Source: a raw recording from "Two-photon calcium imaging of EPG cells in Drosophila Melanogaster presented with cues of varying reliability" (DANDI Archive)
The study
The authors image EPG (head-direction, or compass) neurons in head-fixed Drosophila walking on an air-supported ball, with a stripe on a 360-degree LED panorama and/or wind as direction cues. They ask how cue reliability shapes the head-direction signal and how cues are combined and learned.

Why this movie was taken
It is one of many similar recordings from different flies, not chosen for what it shows. Adult female fly 53 (60D05/GCaMP7f) is early in its session, before any cue conflict. The cue is closed loop (moves with the fly's turns): wind alone until 19.8 s (end of a 589 s block), then bright stripe alone. Two-photon imaging of the protocerebral bridge, which runs across the frame; each half maps the full circle of directions. GCaMP7f brightens with calcium. Top: fluorescence, mean of 12 planes. Bottom: same view, rise above each pixel's 20th percentile, where leftover brain movement also shows. 183 frames over 59.46 s (about 0.33 s each, 3 volumes averaged); motion-corrected, smoothed, rotated; orientation and scale unknown. Fly and cues are not visible. Recorded cumulative heading: 0 to -656° by 15 s, nearly constant to 21 s, then turns both ways, -955° at 58.5 s.

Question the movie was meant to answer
How is EPG activity distributed along the bridge over time, and does it change with the fly's turning or the cue switch?

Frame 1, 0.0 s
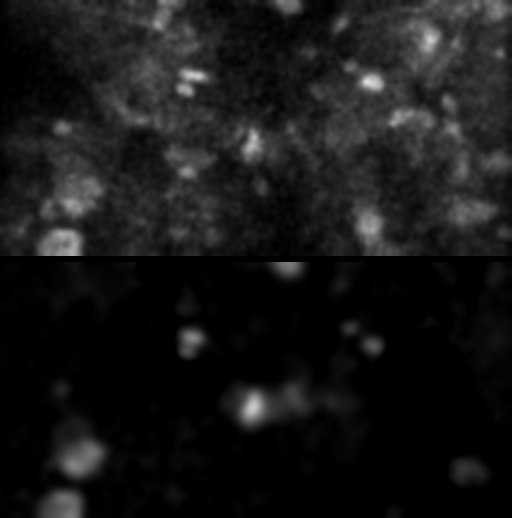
The compass network shows a localized activity state, with calcium concentrated in a few parts of the bridge. Each EPG neuron collects input in one wedge of the ring-shaped ellipsoid body and sends its axon to one bridge glomerulus, so each half of the bridge holds a copy of the full circle of directions. In other work, recurrent excitation and broad inhibition sustain a single bump of activity; turning signals shift it around the ring, and sensory input, visual or wind, anchors it. The bridge should therefore show two matched bumps that step along its halves together as the fly turns.

At this moment wind is the only external cue, and the later switch to the stripe will test whether the signal holds or resets. GCaMP7f reports the strongest calcium rise near the middle of the bridge, spreading weakly to one side, with another rise near one outer end and a faint one near the other. Because the inner and outer ends of each half represent neighbouring directions, this probably is one bump wrapping around the map, seen in duplicate. The rounded, dark-centred profile below the outer end is probably a cell body, and other compact spots may be somata, neurites or residual movement. One frame cannot reveal turning or tracking.

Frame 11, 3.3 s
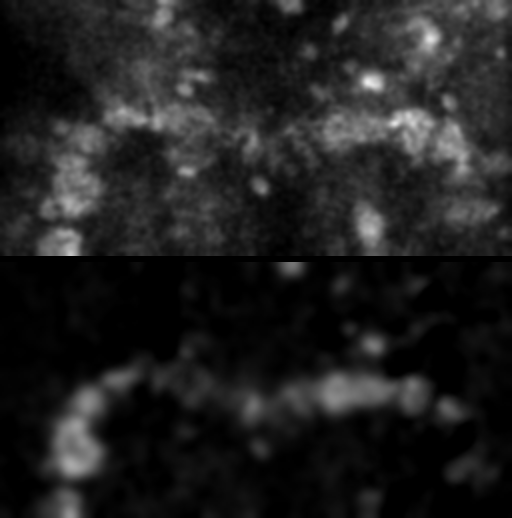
The EPG bump is moving around the compass map, and it reverses direction on the way. By 1.6 s, activity in one half of the bridge has spread from the midline outward. In the other half it has climbed inward from the outer tip, while the first half's outer end has faded, a shift of about 70° of represented heading. By 2.6 s this has undone itself, and by 3.3 s both copies have passed their starting places the other way: one runs up the outer arm, the other from near the midline outward.

Both halves step in the same direction along the bridge each time, and activity leaving one edge of the map reappears at the other. This supports the earlier reading of one wrapped, duplicated bump. The recorded heading goes +35° by 1.5 s and then falls 191° by 3.0 s, so the bump reverses when the fly does. Turning signals probably drove both shifts, with wind feedback moving along. The broader, dimmer bump at 3.3 s may partly reflect averaging and slow calcium decay during fast movement.

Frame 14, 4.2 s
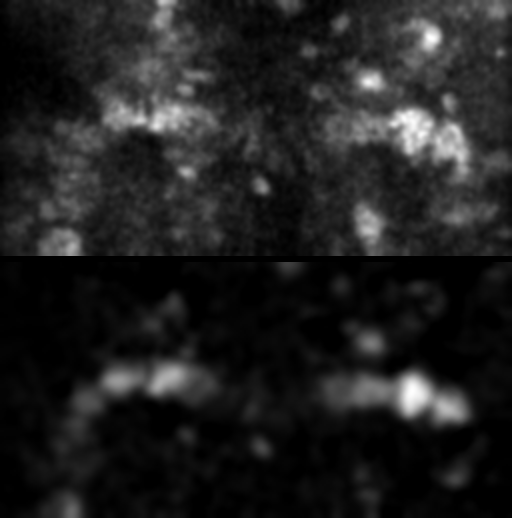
The EPG bump keeps travelling the way it was going at 3.3 s, without another reversal. In one half of the bridge the outer-arm glomeruli fall quiet as calcium rises in the neighbours nearer the midline. In the other half activity leaves the inner glomeruli and builds toward the outer tip, while the midline goes nearly dark. This paired handover is what a single bump passing from wedge to wedge of the ellipsoid body should produce.

The bump covers about 140° of represented heading, roughly three glomeruli if eight span the circle. About half of this comes by 3.6 s; the rest is slower, and the peaks sharpen, which fits the idea that fast movement had blurred the bump at 3.3 s. The dim glow left in the abandoned arm may be calcium still decaying. The fly's recorded heading falls by a further 81° between 3.0 and 4.5 s. Since 1.5 s, heading has changed by about 270° and the bump by about 250°, so the compass is following this turn nearly one-to-one, with wind feedback moving along with it. The stronger peak in one half could reflect uneven expression or depth.

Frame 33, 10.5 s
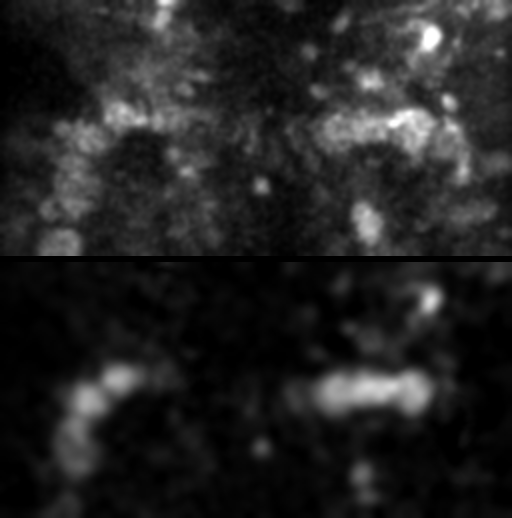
The EPG network first holds its bump in nearly the same place for about four seconds, then swings it out to the edge of the map and back past the held position. Until 8.5 s the same few glomeruli stay active in each half, apart from a further advance of about 40° near 6.2 s that has undone itself by 7.2 s. This is consistent with recurrent excitation sustaining a represented heading, but steady wind feedback could also hold it.

Between 8.5 and 9.1 s the bump advances about 60°, extending to the midline in one half and down the outer tip in the other. Then it reverses: the first copy moves into the outer arm while the second leaves the outer glomeruli for those nearer the midline. At 9.5 s calcium is spread over most of the map, probably because fast movement was averaged. By 10.5 s the bump lies about 95° behind the held position.

The fly's recorded heading falls 169° between 7.5 and 10.5 s, in the sense that earlier pushed the bump forward. The brief advance fits this, but the larger return does not. Either the compass slips under wind alone or a fast opposite turn fell between heading samples. A compact spot beside the bridge brightens slowly during the hold and stays bright after the bump has left, as a soma or neurite with slow calcium might.

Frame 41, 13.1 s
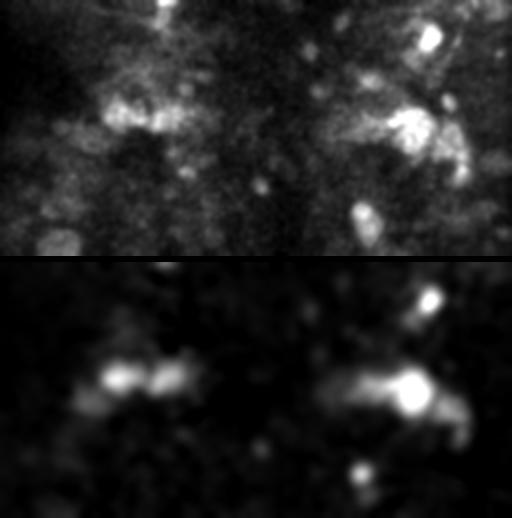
The EPG bump reverses again and steps back toward the heading it held between about 4 and 8 s. By 11.4 s, one half of the bridge has shifted its calcium from the outer arm toward the midline, while the other has shifted it toward the outer tip. Both copies slip back by 12.1 s, then advance again by 13.1 s. The net shift is about 75°, between one and two glomeruli.

The recorded heading changes by only about 20° over this period. The wobble therefore comes either from small turns that cancel between heading samples, with wind as the only external cue, or from drift within the ring attractor itself.

The bump also becomes more concentrated, especially in the half with the stronger peak, which fits stronger or steadier input to those wedges.

A spot below the bridge brightens steadily through the advances and the 12.1 s retreat alike. This fits a soma or neurite that accumulates calcium slowly while the bump stays around its preferred heading, though residual movement remains possible.

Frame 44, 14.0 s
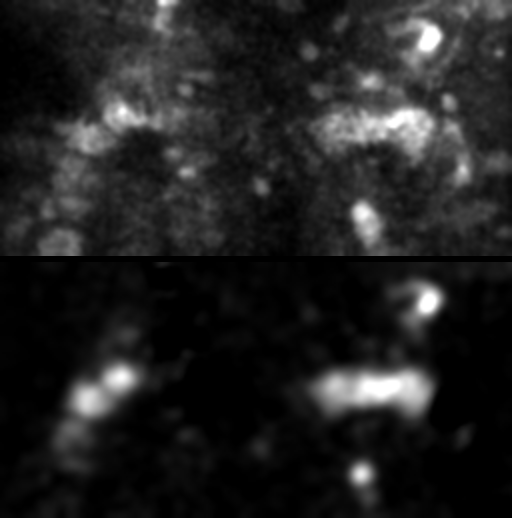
The EPG bump reverses once more, moving smoothly back toward the heading represented at 10.5 s. In one half of the bridge the glomeruli nearest the midline fall quiet as activity passes into the outer arm. In the other, the outer tip goes dark first, then calcium builds step by step toward the midline while the former peak weakens. The shift is about 60° in 0.9 s, probably driven by a modest turn with wind feedback following it, although drift within the ring attractor would look similar.

The second half now carries a broader, flatter profile over about three glomeruli, probably because newly recruited EPG neurons overlap with calcium still clearing from those just left.

The spot below the bridge and a curved process beside the upper spot both brighten as the bump arrives here. They are therefore probably somata or neurites of EPG neurons tuned near this heading.

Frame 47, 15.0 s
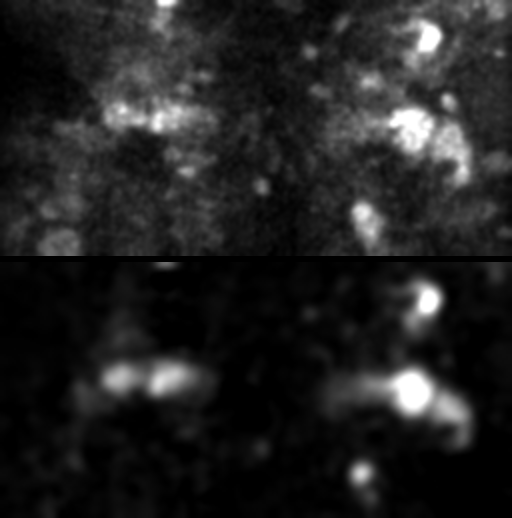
The EPG bump reverses yet again, returning toward the heading it represented at 13.1 s. It first holds almost still until 14.4 s, then moves about 80° by 15.0 s, more than half of it by 14.7 s. In one half of the bridge the outer arm falls quiet as calcium rises nearer the midline, while in the other half the inner glomeruli fade and activity sharpens into a strong peak, spilling into the outer tip. The recorded heading falls 154° between 13.5 and 15.0 s, the sense that moved the bump this way at 3-4 s, so a turn probably drives it, followed about half-way. The dim trail behind the stronger peak probably is calcium still clearing.

Since 4.5 s the heading has turned through more than a full circle, yet the bump is back almost where it was. Either a whole lap was hidden within averaged frames, although no sweep across the midline is visible, or the compass is not following turns one-to-one under wind alone.

The spot below the bridge peaks at 14.4 s and begins to fade once the bump leaves, which fits heading tuning with slow clearance.

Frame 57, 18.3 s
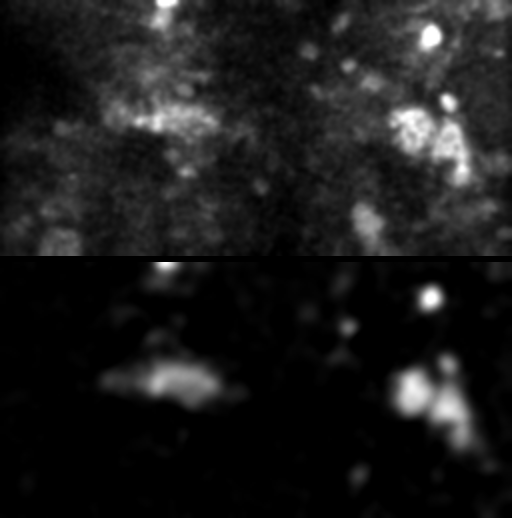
The EPG bump now nearly holds its place, as a compass should while the fly's heading is almost constant. It creeps on in the direction of its last step by about 40°, a little under one glomerulus, mostly before about 17 s. In one half of the bridge the outer glomeruli fade as activity settles nearer the midline; in the other, the strong peak dims while the outer tip brightens until the two are nearly equal. The recorded heading changes by no more than 1°, so a turn does not explain the creep. Drift within the ring attractor or settling toward the wind-anchored position are more likely.

The trail toward the midline behind the stronger peak disappears within one to two seconds, supporting calcium clearance. The bump's slower dimming fits a fly that has stopped turning: in other work EPG activity grows with rotational speed (PMC12724720).

The spot below the bridge and the curved process fade over about three seconds, well behind the glomeruli, while a small spot just above the outer arm brightens with the tip. These fit heading-tuned EPG somata or neurites whose calcium clears slowly.

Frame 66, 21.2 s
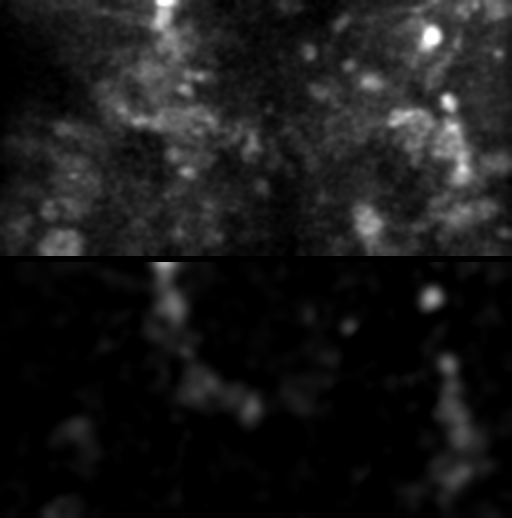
The EPG bump nearly collapses as the wind gives way to the stripe. Through 19.9 s it stays in place, dimming only slightly. By 20.3 s, half a second after the switch, calcium has fallen in both halves of the bridge, and by 21.2 s the inner of the two peaks in the outer arm is almost gone. The weak remainder lies farther along in both copies: against the midline in one half, down the outer tip in the other, a slide of about 65°.

The recorded heading is constant until about 21 s, so turning does not explain the slide. A bump left weak by the loss of wind input may drift, or the stripe may be pulling the map toward a new offset; wind and vision reach the ellipsoid body through different ring neurons (PMC9477501). Visually driven inhibition could also lower activity. A still fly is another possible cause: one other fly in this dataset lost most of its bump while hardly turning under steady wind, and other flies kept theirs through the same switch. The bump slides and does not jump.

A soma and diffuse tissue outside the bridge brighten as the bump fades, so movement in depth may contribute, although the handover matches in both halves.

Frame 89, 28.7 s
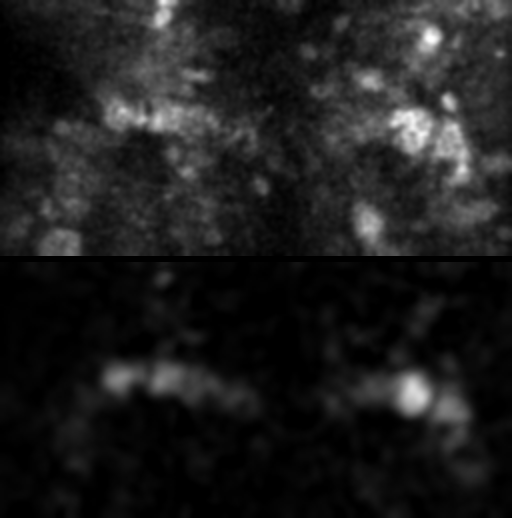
The EPG network recovers its bump and sets it swinging, about seven to nine seconds after the stripe replaced the wind. Until about 26 s only weak activity remains, lowest near 24-25 s, beside the midline in one half and in the outer arm and tip of the other, although the fly makes only small recorded turns. By 27.4 s calcium rises in one outer-arm glomerulus that had stayed weakly active, while the tip goes dark. By 28.1 s the regrown bump has swept about 130°, into the first half's outer arm and the second half's inner glomeruli; by 28.7 s it has slipped about 60° back, leaving both copies broad.

The recorded heading turns 115° between 27.0 and 28.5 s, opposite in sense to the earlier turns, and the bump sweeps opposite to its earlier direction. Strength and movement therefore return together with turning, which probably restored the drive; the stripe may also be starting to anchor the map. The bump seems to regrow from its remnant and then travel, instead of jumping to a new heading. The breadth at 28.7 s fits movement plus calcium still clearing.

The upper spot beside the bridge fades while the bump is weak and starts to recover once the bump sweeps back, consistent with slow, heading-tuned calcium.

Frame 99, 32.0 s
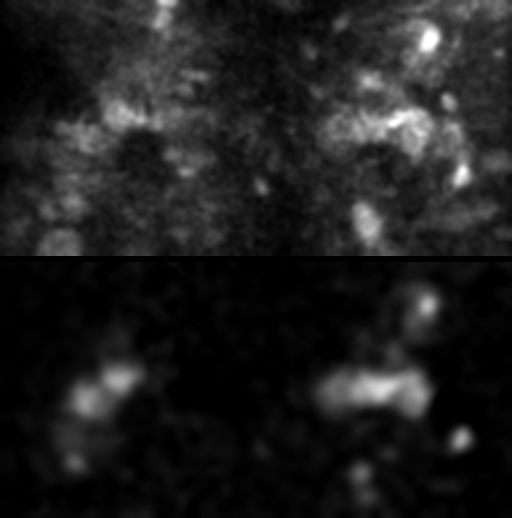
The EPG bump, now under the stripe, keeps travelling, slips back, then returns. By 29.7 s the second half of the bridge has silenced its outer arm and shifted its calcium peak toward the midline, while its copy has left the inner glomeruli for the outer arm, a shift of about 100°. After a brief near-hold, both copies retreat by 31.0-31.4 s and dim, then regain the 29.7 s position by 32.0 s. The recorded heading changes little overall here, by only 24° to 30.0 s and 4° more to 31.5 s. The bump's steps therefore reflect either quick turns that cancel between samples or a map not yet firmly anchored to the stripe.

The bump stays about three glomeruli wide in the second half even during the near-hold, so calcium clearance alone does not readily explain its breadth.

The upper spot goes on brightening while the bump lingers at this heading, as a slowly clearing, heading-tuned soma or neurite would. A separate compact spot on the outer tip brightens while that arm is quiet and stays bright through the retreat, which argues against it sharing the arm's tuning; slow movement in depth remains possible.

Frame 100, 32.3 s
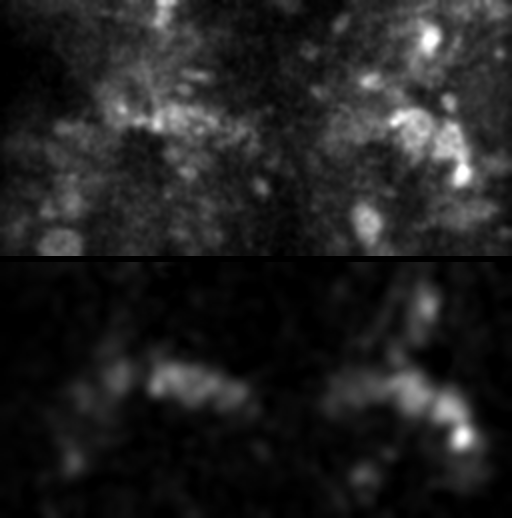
The EPG bump makes one of its fastest shifts so far, going back past the 29.7 s position in the direction of the 31 s retreat. Within a single 0.33 s step, one half of the bridge quiets its outer arm and activates the inner glomeruli out to near the midline, while the other dims its inner glomeruli and recruits the outer arm toward the tip. The match between halves argues against brain movement. The shift is about 125°, nearly three glomeruli. The recorded heading falls 160° between 31.5 and 33.0 s, the sense that has driven the bump this way before, so a rapid body turn probably moved it through turning inputs, with the stripe moving in step.

Both copies are now dimmer and stretched, with a weak trail in the glomeruli just left, as expected from averaging a moving bump plus calcium still clearing.

The compact spot on the outer tip brightens further as the bump reaches it, although it was already bright before the bump came, so overlapping signal from the tip could account for the gain.

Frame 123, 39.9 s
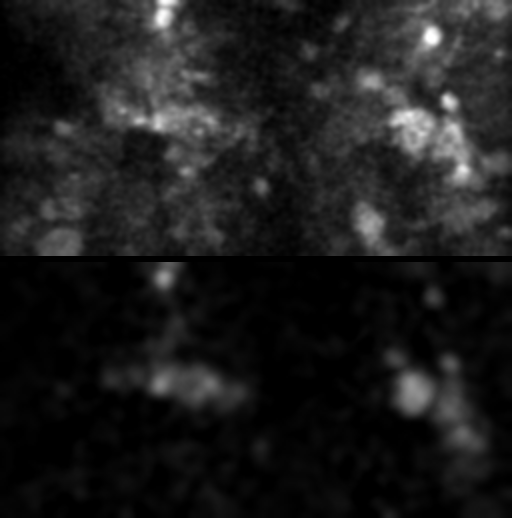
The EPG bump swings back and forth across about 80-100° of represented heading while the stripe is the cue. By 33.7 s it has finished the fast shift: the second half of the bridge concentrates calcium in the outer arm and tip, while its copy gathers near the midline. It reverses by about 90° to 34.6 s and has fully returned by 35.3 s. It retreats again by 37.2 s, brightening in the outer-arm glomerulus, swings forward by 37.9 s, back by 38.6 s and forward once more by 39.2 s, then by 39.9 s has begun to slip back.

The recorded heading alternates too, by +175°, -159° and +126° over successive 1.5 s steps from 33.0 s, and the bump's first three swings have matching senses but are smaller. Alternating turns with the stripe moving in closed loop therefore probably drive them. At 35.0 s the second half shows two bright places separated by a dim glomerulus. One is the compact spot on the tip, so they need not be two competing bumps.

The tip spot tends to brighten and dim with the bump. A spot above the other half brightens slowly across swings in both directions without following each one.

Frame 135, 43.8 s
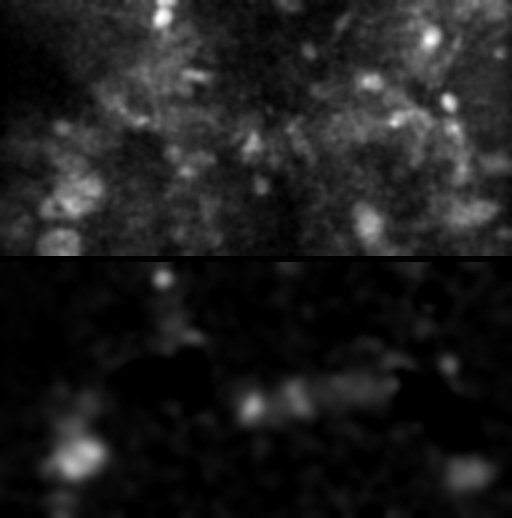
The EPG bump first wavers between neighbouring headings, then crosses the edge of the map. From 39.9 to 43.1 s it advances about one glomerulus overall, toward the midline in one half of the bridge and toward the tip in the other, with matched retreats at 40.8 and 42.5 s.

Between 43.1 and 43.8 s it sweeps on by about 90°. As activity leaves through the midline and the opposite tip, it reappears at the first half's outer tip and in the second half's inner glomeruli. Each half now shows activity at both edges, the clearest evidence yet of one wrapped, duplicated bump. The recorded heading falls 165° between 42.0 and 43.5 s, the sense that drives the bump this way, and the bump moves about 145° from 42.5 to 43.8 s. A fast turn with the stripe moving in step is therefore the likely cause, though a visually driven reset remains possible.

The vacated glomeruli fall to their quiet level within 0.7 s, so slow calcium clearance is a weaker explanation for earlier long trails. The small spot just above the outer arm stays bright after that arm quiets, which would fit a soma or neurite that clears calcium more slowly than the glomeruli.

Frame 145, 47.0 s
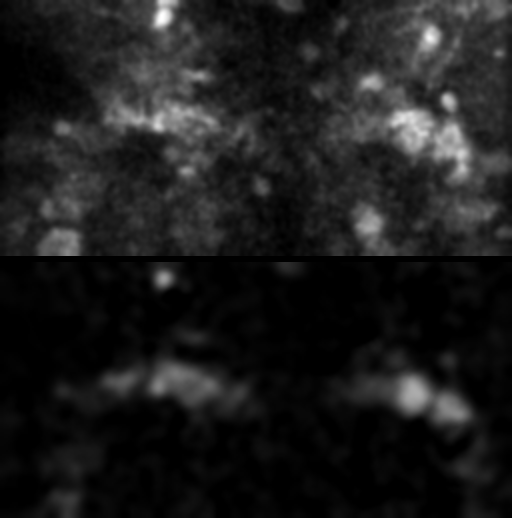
The EPG bump continues briefly past the edge of the map, then turns round and comes back across it. Through 44.8 s it advances: activity strengthens at the first half's outer tip and starts up its arm, while in the second half it spreads outward from near the midline and that half's tip goes dark. At 45.1 s it has already slipped back a little, and by 45.4 s it has crossed the edge the other way, to the first half's inner glomeruli and the second half's tip. These places adjoin the ones just left, because the ends of each half are neighbours on the ring, so the step is only about 60°. The glomeruli on the far side of the map stay quiet, so a completed lap is unlikely.

The bump holds until 46.4 s, then by 47.0 s retreats roughly another 105°. The recorded heading changes by just -20° from 43.5 to 45.0 s, then by +175° to 46.5 s, so the bump reverses as the fly turns back, with the stripe moving in step. The first half's broad, dimmer profile at 47.0 s fits averaging during rapid movement.

The small spot above the outer arm has faded since that arm fell quiet and has not yet brightened on its return, as slow calcium would predict.

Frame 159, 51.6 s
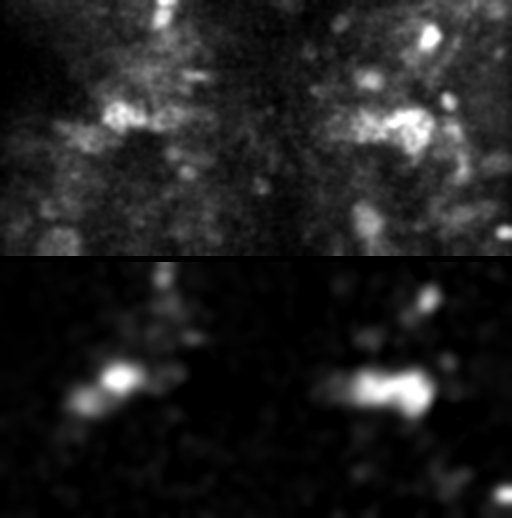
The EPG bump swings widely out and back across the compass map under the stripe. By 47.7 s it has continued its retreat by about 120°: the first half of the bridge activates its outer arm, while the second half shifts toward the midline. By 49.0 s it has reversed by about 165°, nearly four glomeruli, settling in the first half's inner glomeruli and the second half's outer arm and tip; the near bridge-wide glow at 48.0 s fits a fast sweep being averaged. It turns back from 49.3 s and by 51.6 s lies within a glomerulus of its 47.7 s position.

The recorded heading changes by under 30° between successive samples from 46.5 to 49.5 s, so turns behind the outward swing would have had to cancel between samples. From 49.5 to 51.0 s it rises 90°, the sense that fits the return.

At 51.6 s the copies look brighter and more compact than at 47.7 s, but calcium summed along the bridge is nearly the same. The bump is probably just less smeared by movement, not more strongly driven.

The upper spot beside the second half brightens at 47.7 s, fades by 50.0 s and returns with the bump, fitting a heading-tuned EPG soma or neurite. A compact structure at the far outer edge starts to brighten near 49-50 s and stays bright; it does not follow the bump.

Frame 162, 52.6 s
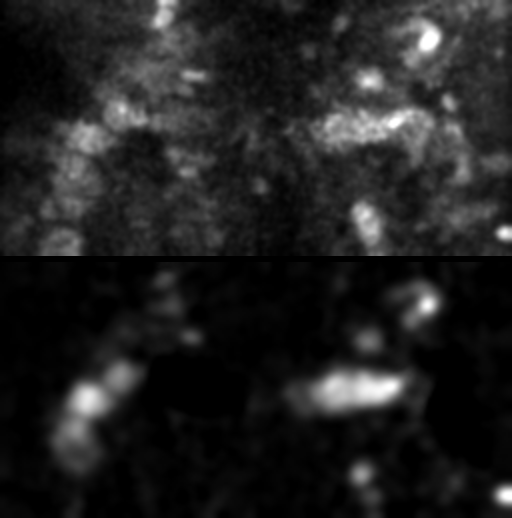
The EPG bump keeps moving in the direction it took from 50.0 s, crossing about 55° of represented heading, a little over one glomerulus. It nearly holds until 51.9 s, then most of the handover comes by 52.3 s. In the first half of the bridge the peak passes down the outer arm, recruiting the glomeruli below it. In the second half, the outermost active glomerulus falls quiet within about 0.7 s as calcium spreads toward the midline. The recorded heading rises 144° between 51.0 and 52.5 s, the sense that moves the bump this way, so a turn with the stripe following probably drives the shift.

Both copies become broader and less peaked than at 51.6 s, probably because new EPG neurons activate while calcium clears from those just left.

The curved process around the upper spot brightens by 52.6 s, as it did at 14.0 s when the bump reached a nearby heading. This strengthens the case that it is the rim of a heading-tuned EPG soma, although the spots above and below that half brighten too, so slow movement in depth could contribute.

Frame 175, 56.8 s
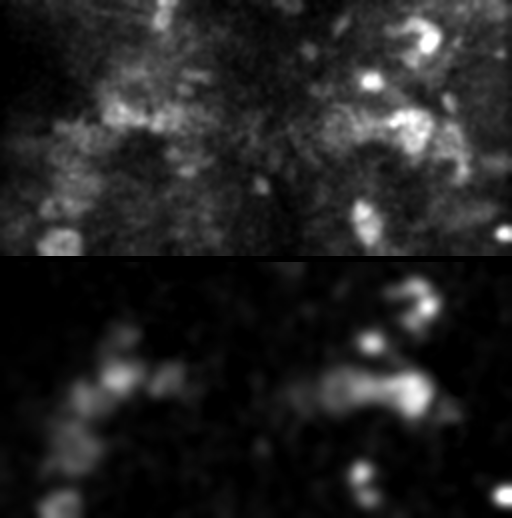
The EPG bump swings modestly back and forth around the heading of 52.6 s, ending with a fast reversal. By 53.9 s it has slipped about 30° back: the first half of the bridge recruits glomeruli toward the midline and the second half extends into its outer arm. It returns by 54.9 s and advances further by 56.2 s, to the first half's lower outer arm and toward the midline in the second. By 56.8 s both copies have jumped back about 60°.

The fly's recorded heading falls by 319° between 52.5 and 54.0 s and by 539° in all by 57.0 s. That should drive the bump one and a half times round the map, yet its net shift is only about 40°. The broad profile at 53.9-54.2 s could hide a very fast lap, but the opposite side of the map stays nearly dark. More likely the compass slips against the turning here, even with the stripe present.

At 56.8 s the second half has a sharp new peak with a dim tail behind it, while its copy is weak and broad, probably because calcium from the vacated glomeruli is still clearing.

The curved process stays bright through these small swings. The soma below the first half's outer end brightens as that arm is recruited and lags behind the reversal, as slow calcium in a tuned neuron would.

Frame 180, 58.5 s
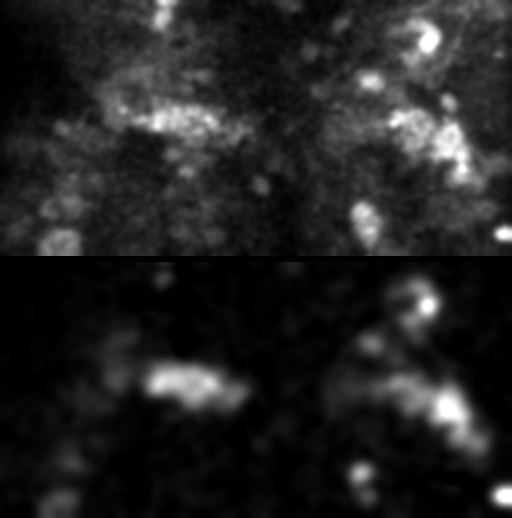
The EPG bump swings one way, pauses, then sweeps far back past its starting heading. By 57.5 s it has undone about half of the jump seen at 56.8 s: the first half of the bridge is active down its outer arm, while the second half's peak moves toward the midline. It nearly holds until 57.8 s, then reverses. By 58.5 s it has swept about 150°, more than three glomeruli, two thirds of it in the last 0.33 s, as the first half fills its inner glomeruli and the second its outer arm and tip. The recorded heading falls 84° between 57.0 and 58.5 s, the sense that drives the bump this way, so a fast turn with the stripe following is likely, although the bump moves farther than the fly and a visually driven correction could contribute.

The first half's outer arm stays weak and broad through the near-hold, yet its inner glomeruli become bright at 58.5 s. Uneven expression or depth therefore probably contributes to the difference between halves, besides clearing calcium.

The curved process starts to dim as the bump leaves, still much brighter than the vacated glomeruli, as slow calcium would predict.

